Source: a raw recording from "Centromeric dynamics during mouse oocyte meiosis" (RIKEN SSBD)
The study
Confocal time-lapses of mouse oocytes in meiosis, on SUMO, PIAS ligases, Sgo2 and PP2A at centromeres, and on centromeric cohesion.

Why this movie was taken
It is one of eight listed recordings of a dominant-negative PIAS tethered to kinetochores via CENP-C, four with a Rec8 fragment that is cleavable by its name (Rec8f, as here) and four with a non-cleavable one (Rec8f(nc)), apparently for comparison. Rec8 is a meiotic cohesin subunit that separase can cleave. Left: fluorescence, maximum projection of 10 planes 2.6 µm apart; green is mNeonGreen on the fusion, magenta is H2B-mCherry (chromosomes). Right: transmitted light, middle plane only. 0.119 µm per pixel, 30 µm field. 160 frames, about 5.85 min apart, 0 to 930.9 min; 3 are missing and black. The stage at the start and any treatment times are not recorded. Whole-field jumps are probably re-centring. Images are smoothed, gamma 0.8, with one fixed contrast per channel; a weak channel may show mostly background. Bleaching is uncorrected. Depth is lost in the projection. The recording was not selected for what it shows.

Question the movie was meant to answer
How do the chromosomes behave over time in an oocyte expressing this fusion, and where and when, if at all, is its green signal visible?

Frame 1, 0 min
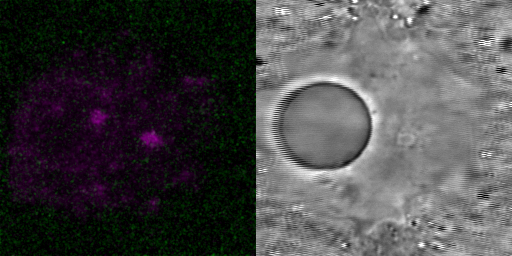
This is a fully grown-looking mouse oocyte in prophase I arrest, with its nucleus (the germinal vesicle) intact: a smooth, granule-free nucleoplasm surrounds a compact nucleolus about 11 µm across, and H2B-mCherry is faintly spread through this region. Chromatin is not yet condensed into individual bivalents. Two brighter H2B foci are probably clustered pericentromeric heterochromatin; one coincides with a small ring-like body in transmitted light. A faint H2B shell encloses the nucleolus, about 1.5 times brighter than the chromatin just outside it, which suggests at least a partly surrounded-nucleolus configuration, typical of oocytes close to meiotic competence, although much chromatin lies elsewhere.

On resumption, CDK1 normally drives envelope breakdown, the nucleolus disperses, and the 20 bivalents condense and align on a spindle. Separase then cleaves Rec8 along the arms to part homologs, while Sgo2–PP2A keeps centromeric Rec8 dephosphorylated and protected, so sister chromatids stay paired until meiosis II. PIAS ligases attach SUMO to target proteins. The CENP-C end should concentrate the dominant-negative PIAS at kinetochores. By its place in the fusion's name, the Rec8 fragment is probably a link between PIAS and CENP-C that separase could cut at anaphase, limiting the block to the time before it.

The mNeonGreen channel shows only scattered noise, with no centromeric foci. The fusion may be barely expressed so far, or kept out of the nucleus; both are guesses.

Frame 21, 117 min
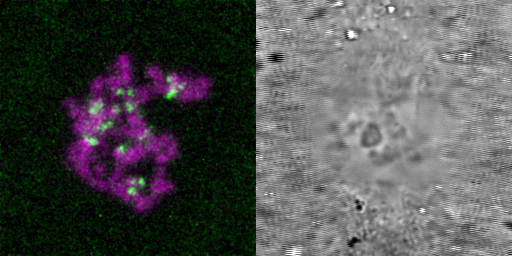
The oocyte has resumed meiosis and broken down its germinal vesicle. Until 76 min the nucleus stayed intact and its chromatin dispersed. By 100 min the chromatin had condensed and drawn in around the still-large nucleolus inside a still-visible nuclear border, so condensation began before breakdown. The nucleolus, about 10 µm across at 100 min, is crenated and about 7 µm at 105 while the border still shows, and only remnants of 2–3 µm are left from 111 min, when that border blurs. This order and abruptness fit rising CDK1 activity, which in other work disassembles lamina and nucleolus. H2B-mCherry now marks a clumped mass of condensing chromosomes with individual bivalents unresolved.

The mNeonGreen fusion now forms discrete foci, many clustered, on the chromosomes, as expected for CENP-C–directed kinetochore binding. None was visible at 105 min, the first faint ones appear at 111, and they are bright by 117. Such a sudden onset, in step with the opening of the envelope, makes low expression alone less likely: more probably the fusion was dilute in the cytoplasm and reached centromeres once the envelope opened, although ongoing synthesis or newly exposed binding sites could contribute. Its effect on SUMOylation is not shown.

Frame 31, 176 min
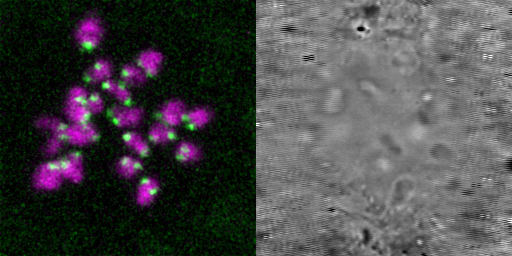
The oocyte is in early prometaphase I: its chromosomes have compacted into rounded bodies, many now separate and probably individual bivalents, though some still overlap in projection. From 129 to 146 min the clump resolved while staying together. By 176 min its bodies had scattered, spreading from about 15 to 23 µm along one axis. Outward pushing by a growing microtubule mass, as in other mouse oocytes, is a likely cause, but microtubules are unlabelled. No plate has formed.

The fusion has stayed on the chromosomes as compact foci, sharper since 117 min. Some elongated bodies carry foci at opposite ends, as expected for bivalents of telocentric mouse homologs; others show neighbouring foci on one side. This fits kinetochore binding and unsettled orientation, but does not prove attachment or tension.

The nucleolar remnants have largely dispersed. A scalloped edge around the former nuclear area was clear from 129 to 146 min, then faded, probably residual membrane or the edge of an organelle-excluding zone.

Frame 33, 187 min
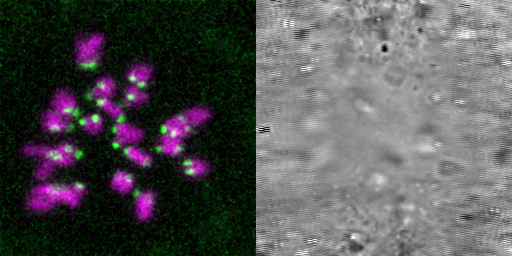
The oocyte is still in prometaphase I, and the outward dispersal of its chromosomes seems to have stalled: the set spans about 22 µm, as it did 11 min ago, and no plate has formed. The bivalents now mainly shift and turn within this arrangement. Many peripheral ones carry their fusion-marked kinetochores on the side facing the middle of the group, with arms pointing outward. The bivalent at one edge has two adjacent foci facing inward, and the one at the opposite edge now shows a focus only on its inner side.

In other mouse oocytes, chromosomes ride on a microtubule ball in this arms-out arrangement before biorienting, so that is a likely basis here, although the spindle is unlabelled. One slender central bivalent keeps foci at opposite ends throughout, consistent with stretching between poles, but tension is not shown.

The fusion remains confined to kinetochore-like foci. Changes in individual brightness are probably tilt, depth or noise rather than loading or loss.

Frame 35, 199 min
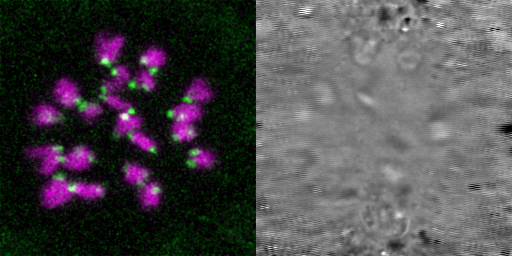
The oocyte remains in prometaphase I, its bivalents reorienting within a set whose overall spread, roughly 21–23 µm, has barely changed. Overlapping neighbours at the group's edges have moved or turned apart in projection, so I can now distinguish about 20 bodies. That fits the expected 20 bivalents with homologs still joined, although the count is approximate, and no plate has formed.

Several peripheral bivalents still hold their fusion-marked kinetochores inward. Near the centre, one that had two foci on the same side until 193 min now has a bright focus at one end and a faint one roughly opposite. It has probably rotated, perhaps as microtubule attachments change, but tilt could also contribute. Its elongated neighbour shows end foci that vary in brightness.

The fusion remains at kinetochores. Inward foci on one edge bivalent fade at 193 min and return by 199, supporting tilt or depth over unloading. The slender bivalent's lower focus also becomes indistinct at 193, so its bipolar stretching remains tentative.

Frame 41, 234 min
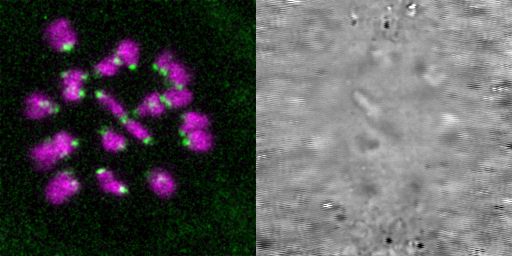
The oocyte is still in prometaphase I about two hours after envelope breakdown, its bivalents reorienting individually without congressing. The set still spans about 22 µm with no plate. In other mouse oocytes biorientation takes hours as kinetochore attachments are repeatedly made and lost, so this alone does not point to an effect of the fusion.

The evidence for bipolar stretching has strengthened for one slender central bivalent: it carries fusion foci at both ends from 205 min onward, stays about 4 µm long, and matches a rod in the transmitted-light mid-plane, so it probably lies nearly flat. A second slender bivalent now lies end to end with it, which may reflect a shared local microtubule axis. A third, near the edge, has drawn away from its neighbour and also shows end foci. Another elongates at 211–217 min, then looks round again, from tilt or lost attachment.

Many peripheral bivalents still face their kinetochores inward, including one that has moved outward and become isolated. The fusion remains confined to kinetochore-like foci.

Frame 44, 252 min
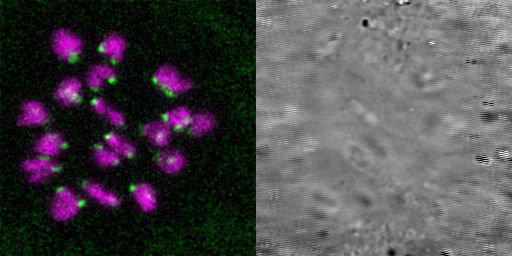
The oocyte remains in prometaphase I, but several bivalents now share an orientation, an early hint that a common spindle axis is emerging. By 252 min four central and lower bivalents lie nearly parallel: the two slender ones, a shorter neighbour and the one near the edge, which straightened from a bent form by 240 min. Fusion foci mark opposite ends of all four in at least some frames, consistent with stretching along one microtubule direction, although the spindle is unlabelled. The slender pair has slipped from end to end to a sideways offset, bringing the second beside the shorter bivalent. The first shows a waist at 252 min, probably between homologs still held together by chiasmata, not separation.

Elsewhere organisation is incomplete. Peripheral bivalents still face kinetochores inward; one rotates to do so between 240 and 246 min, while overlapping edge pairs move apart. The set still spans 22–23 µm without a plate, and the fusion remains confined to kinetochore-like foci.

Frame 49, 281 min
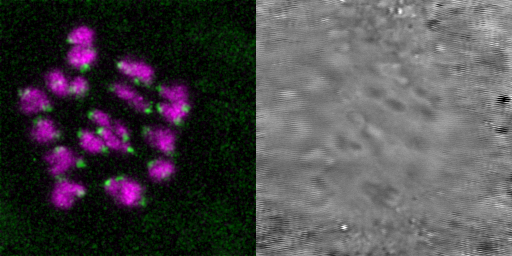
The oocyte is still in prometaphase I, but biorientation is probably spreading to more bivalents. One rounded bivalent, with its fusion foci on the inward side, moves inward between 269 and 275 min. It becomes a rod with a focus at each end, parallel to the central bivalents, and stays so at 281 min. Its outer neighbour looks elongated along a similar direction by 281 min, though two overlapping bodies could give the same shape. The quick conversion of the first fits a kinetochore being captured from the opposite pole, though tilt may contribute. The shared direction strengthens the case for a common spindle axis.

The first slender bivalent slides lengthwise past the second until they overlap. It reaches about 5 µm, its two halves still joined, supporting stretching rather than separation.

The set narrows from about 23 to 20 µm across, mainly as an outlying bivalent rejoins its neighbours by 258 min. Left-side peripheral bivalents keep their kinetochores inward, and two lower ones now overlap. No plate has formed, and the fusion remains in kinetochore-like foci.

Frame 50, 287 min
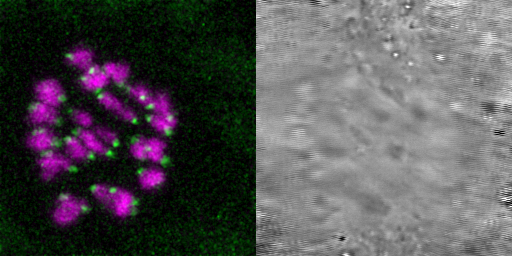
The oocyte remains in prometaphase I, with biorientation probably still spreading while its bivalents draw closer together. The set narrows from about 20 to 17–18 µm across as several edge bivalents move inward, but its long dimension stays near 21 µm and no plate has formed.

The bivalent that became a rod at 275 min keeps its end foci about 5 µm apart, so stable stretching now looks more likely than tilt. A rounded bivalent on the same side becomes two-lobed, with fusion foci at opposite ends along the shared direction, probably another conversion.

The first slender bivalent stretches further, to roughly 6.5 µm between its foci. H2B is very weak between its halves, but they remain aligned. A thin chiasmatic link is likely, though early homolog separation cannot be excluded.

The fusion stays at kinetochore-like foci.

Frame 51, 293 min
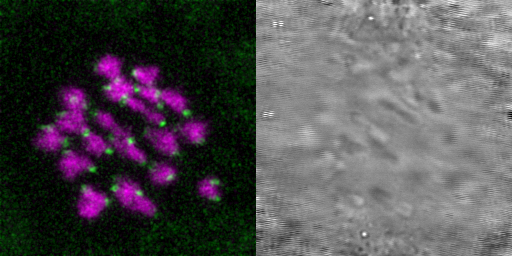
The oocyte remains in prometaphase I, and the first slender bivalent now looks more securely joined. Its end foci draw back from about 6.5 to 5 µm apart, and faint H2B again spans its halves. That recoil favours an elastic chiasmatic link under fluctuating tension over early homolog separation.

The second slender bivalent slides roughly 2.5 µm lengthwise past its shorter neighbour while keeping its length, as expected if both ends are attached and the pulls on them are rebalancing. The rod formed at 275 min still holds its foci about 5 µm apart. Two parallel rods now appear in the transmitted-light mid-plane, supporting a common spindle axis.

Alignment is not yet general. Many left-side bivalents remain rounded, and no plate has formed. A small chromosome body with two outward-facing foci now lies beyond the group. It may have moved out or entered the imaged depth, so its origin is unclear. The fusion stays kinetochore-confined.

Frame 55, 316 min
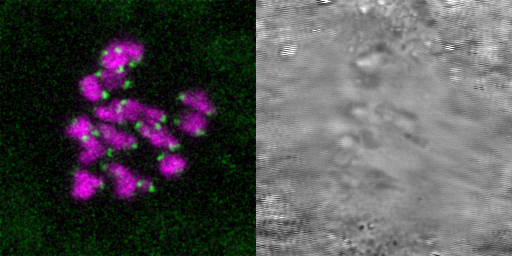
The oocyte remains in prometaphase I, its bivalents drawing together only loosely and perhaps for the moment. The group becomes uneven, about 17 by 20 µm, lying roughly across the axis shared by the stretched bivalents, without a plate.

The small outlying body makes the clearest move. By 299 min its fusion foci sit at opposite ends, parallel to that axis. It then closes on its neighbours by about 2 µm per frame and merges with the central group by 310 min. Biorientation followed by microtubule-driven congression is likely, though depth is hidden and its identity is less certain after it overlaps others.

Biorientation is probably still spreading. A bulky central bivalent shows foci 4–5 µm apart from 299 min, and two on the far side show end foci by 316 min, though this pair lies apart from the group. One slender central bivalent holds at 5–5.5 µm, so its homologs remain joined under steady stretch. Faint parallel streaks in transmitted light suggest spindle fibres.

Several left-side bivalents remain rounded with inward kinetochores, so no true plate exists. The fusion stays kinetochore-confined.

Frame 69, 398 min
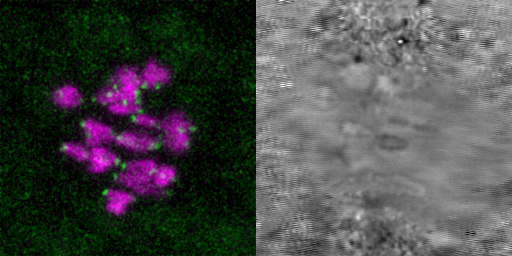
The oocyte is still in prometaphase I nearly five hours after envelope breakdown: individual bivalents move in while others stay out, so congression is not yet holding. The set stays about 16–20 µm across in both directions and no plate forms.

On the right flank, the two neighbouring bivalents and the lower isolated one stay outside until 381 min, then draw close by 386 and meet or overlap the main group by 398. On the left, a bivalent stands apart at 345 min and rejoins; another, perhaps different, is isolated from 381 min with its kinetochores facing inward. Such traffic fits attachments still being corrected.

Central bivalents remain rods with end foci, so homologs are still joined. Their shared direction has turned slightly, by about 10–20°, along with the faint streaks in transmitted light, suggesting the spindle or whole oocyte rotated.

The fusion's foci stay on kinetochores but are slowly dimming while H2B holds steady, and a diffuse mNeonGreen-channel haze is building in the cytoplasm outside the spindle region. Bleaching of the bound pool, slow exchange and continued synthesis could all contribute. Without a control the slow alignment cannot be attributed to the fusion.

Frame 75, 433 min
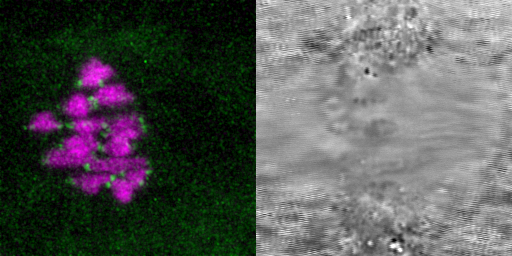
The oocyte is in late prometaphase I, and its bivalents are again gathering across the spindle axis, this time more persistently. Between 398 and 404 min the set narrows along that axis from about 16 to 13 µm and then stays near 13–15 µm, while its length across it remains 17–18 µm. The left outlier reaches the group by 404 min and the lower right one by 410, probably through microtubule-driven congression. Near-parallel streaks in transmitted light, clearer by 433 min, run across this broad band, supporting the inferred axis.

Congression is still incomplete. At 422 min many bivalents lie in two staggered columns, with numerous fusion foci between them, but bodies occupy the gap again by 427. Kinetochores do not lead two outward-moving sets, so this is not anaphase. A left-side bivalent lies outside at 433 min with foci about 4 µm apart along the axis, suggesting biorientation without stable alignment. The top bivalent has paired inward foci and outward arms, as at the edge of a spindle. The fusion's bright foci remain on kinetochores.

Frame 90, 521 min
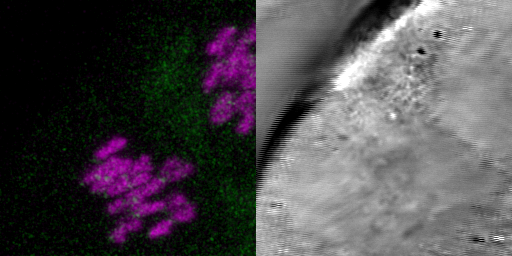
The oocyte has entered anaphase I: its chromosome group, still single at 509 min, has become two by 521 min, with centres at least 17 µm apart and no H2B bridging the gap. Homologs have therefore most likely parted, as expected once APC/C activates separase to cleave arm Rec8, though neither is imaged. Both sets contain rods parallel to the division axis, as when arms trail kinetochores, but sister-chromatid cohesion cannot be judged. Onset nearly 7 h after envelope breakdown is not unusual for mouse oocytes.

Alignment never became tight. At 463 min the set was about 12 µm deep with foci on both flanks, yet outliers reappeared by 480 and one bivalent remained apart at 504. Mouse oocytes can enter anaphase with some misalignment. The spindle axis meanwhile tilted by about 40°, and the sets lie roughly parallel to the nearest visible cortex.

The fusion's foci drop abruptly, to about a third of their strength just before anaphase, while H2B dims by about a quarter. Separase cutting the Rec8 link, and so freeing the mNeonGreen–PIAS part from CENP-C, is an attractive explanation; greater depth could add to the drop, whereas gradual bleaching would not be so sudden.

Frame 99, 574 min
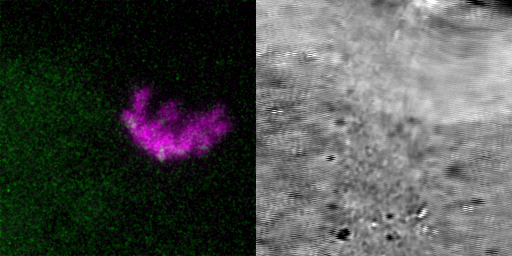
The oocyte has moved from anaphase I into telophase-like compaction, probably while dividing its cytoplasm. Between 521 and 533 min the homolog sets draw further apart, from about 17 to at least 25 µm, with no lagging chromosomes visible. At 527 min a granular line crosses the midzone and the surface beside it begins to indent; by 533 min a deep notch lies on the same side as the gap. This fits a furrow cutting off the first polar body, as actomyosin contracts, but completion and polar body size are not shown.

After the field shift, one set remains in view, most likely the same lower-left set. Its rods first trail toward the other set's expected position, then merge into a compact crescent by 574 min. Faint fusion foci persist along its convex edge, consistent with kinetochores leading and arms trailing, so some fusion is still bound. No decondensation is evident. Sister cohesion remains unreadable, and the diffuse mNeonGreen-channel haze nearby may be fusion, fragments freed by cleavage, or autofluorescence.

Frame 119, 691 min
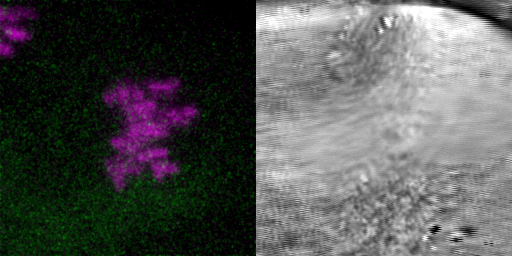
The oocyte has left telophase and built what is probably a meiosis II spindle without visibly decondensing its chromosomes, as expected when CDK1 activity returns with no S phase. The retained set stays a compact crescent until 591 min, then loosens into separate bodies by 615. By 632–650 min these spread over at least 18–20 µm, partly out of view, resembling prometaphase II. By 691 min most form an uneven band about 13 µm long, with many rods lying across it. Parallel streaks in transmitted light run along those rods, so congression on a bipolar spindle is likely.

A V-shaped body at 632 min could be sister chromatids joined at their centromeres, but overlap is possible. Neither a count nor intact cohesion can be established.

A second H2B group enters near the edge, clearest at 691 min. It is probably the polar body set, although misplaced oocyte chromosomes remain possible. Fusion foci are still visible on the crescent at 591–597 min, fade as the set loosens, and are indistinguishable from 626 min. H2B dims by about a third over the same minutes, so the chromosomes may have moved deeper; unloading, cleavage, degradation or bleaching may add to the loss. The cytoplasmic haze persists.

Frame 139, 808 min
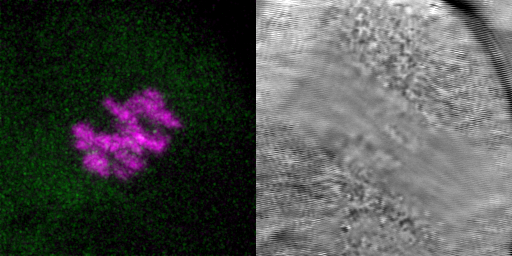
The oocyte is most likely holding in a metaphase II-like state: its chromosomes stay in one band about 11–13 µm long for nearly two hours, without parting into two sets. Unfertilised mouse oocytes normally arrest here through Emi2's inhibition of APC/C, although this hold is still too short to prove arrest.

Alignment remains dynamic. One body leaves the band toward a pole by 732 min, stands clear at 749, then returns by 767, consistent with attachment correction. The slit at 790 min runs along the spindle axis, not across it, so it is not anaphase. By 808 min the band looks looser, with rods projecting poleward.

Between 708 and 790 min the band and the granule-free streaked zone turn together by roughly 40°, suggesting spindle or whole-oocyte rotation. Sustained alignment favours many sisters still being paired, because lone chromatids cannot biorient normally, but some premature separation remains possible. The fusion stays at or near background until about 770 min. From then a few faint spots on the chromosomes, about six where noise predicts one, hint at a weak centromeric signal, as H2B also brightens; individual spots cannot be followed between frames.

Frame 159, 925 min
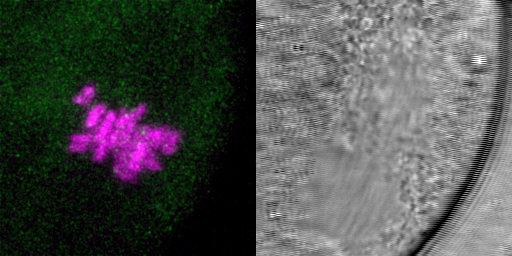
The oocyte is still holding at metaphase II, now nearly four hours after the band was first seen, which strengthens the case for arrest. The looseness at 808 min was transient: the chromosomes draw into a tighter band by 826 min and stay about 12–13 µm long through 907, without parting. Rods lie parallel to the spindle axis, and those jutting poleward differ between frames, as expected if attachments are still fluctuating. By 884–907 min, streaked, granule-free zones flank the band, outlining a probable bipolar spindle about 28 µm long.

The band and streaks turn together by roughly 80–90°, while the nearest cortex also swings around them. The spindle stays roughly parallel to it, favouring whole-oocyte rotation or movement along the cortex over spindle turning alone. At 925 min one spindle half is unclear, probably tilted out of plane.

A body about 3 µm long now stands clear at the band's edge. It could be a sister pair or a lone chromatid, so the state of centromeric cohesion remains unresolved. The fusion gives faint spots on the chromosomes, about ten per frame from 872 min where noise alone predicts one. A weak residual or reloaded centromeric pool is therefore likely, although single spots cannot be followed and cytoplasmic haze dominates.

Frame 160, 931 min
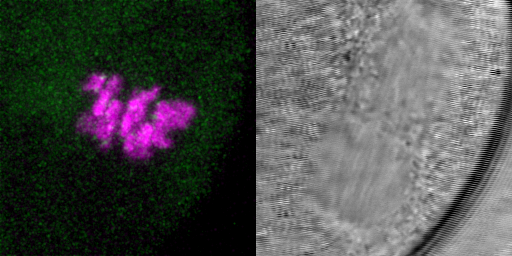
The oocyte ends the recording still holding at metaphase II, four hours after the band was first seen, most likely under Emi2-mediated arrest. Its chromosomes remain in one uneven band about 13–14 µm long. A narrow cleft has opened within it, but runs along the spindle axis between neighbouring rods, so this is lateral spacing rather than anaphase.

The detached body now lies against the band's edge beside other short rods, as expected if attachments are still fluctuating, although rotation could also have closed the gap in projection. Streaked, granule-free zones are again visible on both sides, supporting my view that one spindle half had only tilted out of plane.

Faint mNeonGreen spots still lie on the chromosomes, about ten where noise predicts one, so a little fusion probably remains at or has returned to centromeres. Bright kinetochore foci were limited to meiosis I; they dropped at anaphase and fell below detection in early meiosis II. Without counts or resolved sister kinetochores, centromeric cohesion stays unresolved, and this recording alone cannot show the fusion's effect.

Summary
This oocyte matures from prophase I arrest to a metaphase II-like hold. Its nucleus breaks down at about 105–111 min, presumably as CDK1 rises, and its chromosomes resolve into about 20 bivalents, scattered by 176 min. The bivalents first face their kinetochores inward. From about 234 min more of them stretch along a shared axis, with kinetochores at opposite ends and homologs joined, as expected when chiasmata and arm cohesion resist spindle pulling. Congression is slow and reversible from 316 to 504 min, and alignment never becomes tight.

Homologs part between 509 and 521 min, fitting separase cleavage of arm Rec8. A deep cortical notch by 533 min suggests polar body formation, though completion is not shown. The retained set compacts into a crescent by 574 min, loosens, and forms a band by 691 min without visible decondensation. Through 931 min it does not divide, consistent with Emi2-mediated arrest. Spindle, separase and CDK1 are inferred throughout, not imaged.

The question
The movie answers it partly. It clearly shows the chromosomes completing homolog separation and then holding in a metaphase II-like band (117–176, 234–521 and 691–931 min). The fusion's location is also clear in meiosis I: no foci through 105 min, faint ones at 111, and compact bright kinetochore-like foci from 117 min that dim slowly. They fall to about a third between 509 and 521–539 min, persist faintly to about 597, and are indistinguishable from 626 min. From about 780 min faint spots return on the chromosomes, about six to eleven per frame where noise predicts one. They probably mark a weak centromeric pool, but single spots cannot be followed. Cytoplasmic haze, which may include autofluorescence, builds from about 330 min.

It does not show whether the fusion altered SUMOylation, alignment or centromeric cohesion. Sister chromatids were not resolved or counted. Foci also drop at anaphase I in three companion Rec8f(nc) recordings, so one movie of each kind would not settle the question; an untreated control is also missing.

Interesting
1. The fusion reaches kinetochores as the envelope opens and drops at anaphase I. By its name the Rec8 fragment probably links PIAS to CENP-C, so separase may free the mNeonGreen–PIAS part, as it does in Scc1- or Rec8-based separase sensors (PMC12017502). I am confident of the drop, not of cleavage. Just after anaphase foci keep about 0.3 of their signal here and in another Rec8f oocyte, against 0.4–0.5 in three Rec8f(nc) oocytes, and H2B dims too. A Rec8f oocyte that never divided kept its foci to 803 min, so imaging time alone is a poor explanation. Depth-corrected imaging with an uncut CENP-C marker would test this.

2. Anaphase follows although one bivalent stood apart at 504 min. In mouse oocytes rare misaligned bivalents do not block the first division (PMC3898714), so the checkpoint may simply tolerate it, or the fusion may slow alignment; in worm oocytes a PIAS ligase promotes congression (PMC5222697). The outlier is clear, but its cause is not. Compare with tether-only and catalytically active PIAS, imaging Mad2 and microtubules.

3. One slender bivalent stretches from about 5 to 6.5 µm, then shortens to 5 µm with faint chromatin again between its halves (281–293 min). This suggests an elastic chiasmatic link under fluctuating tension; I am moderately sure, because tilt and overlap remain possible. Faster three-dimensional tracking, with microtubule depolymerisation or laser cutting of kinetochore fibres, would test it.

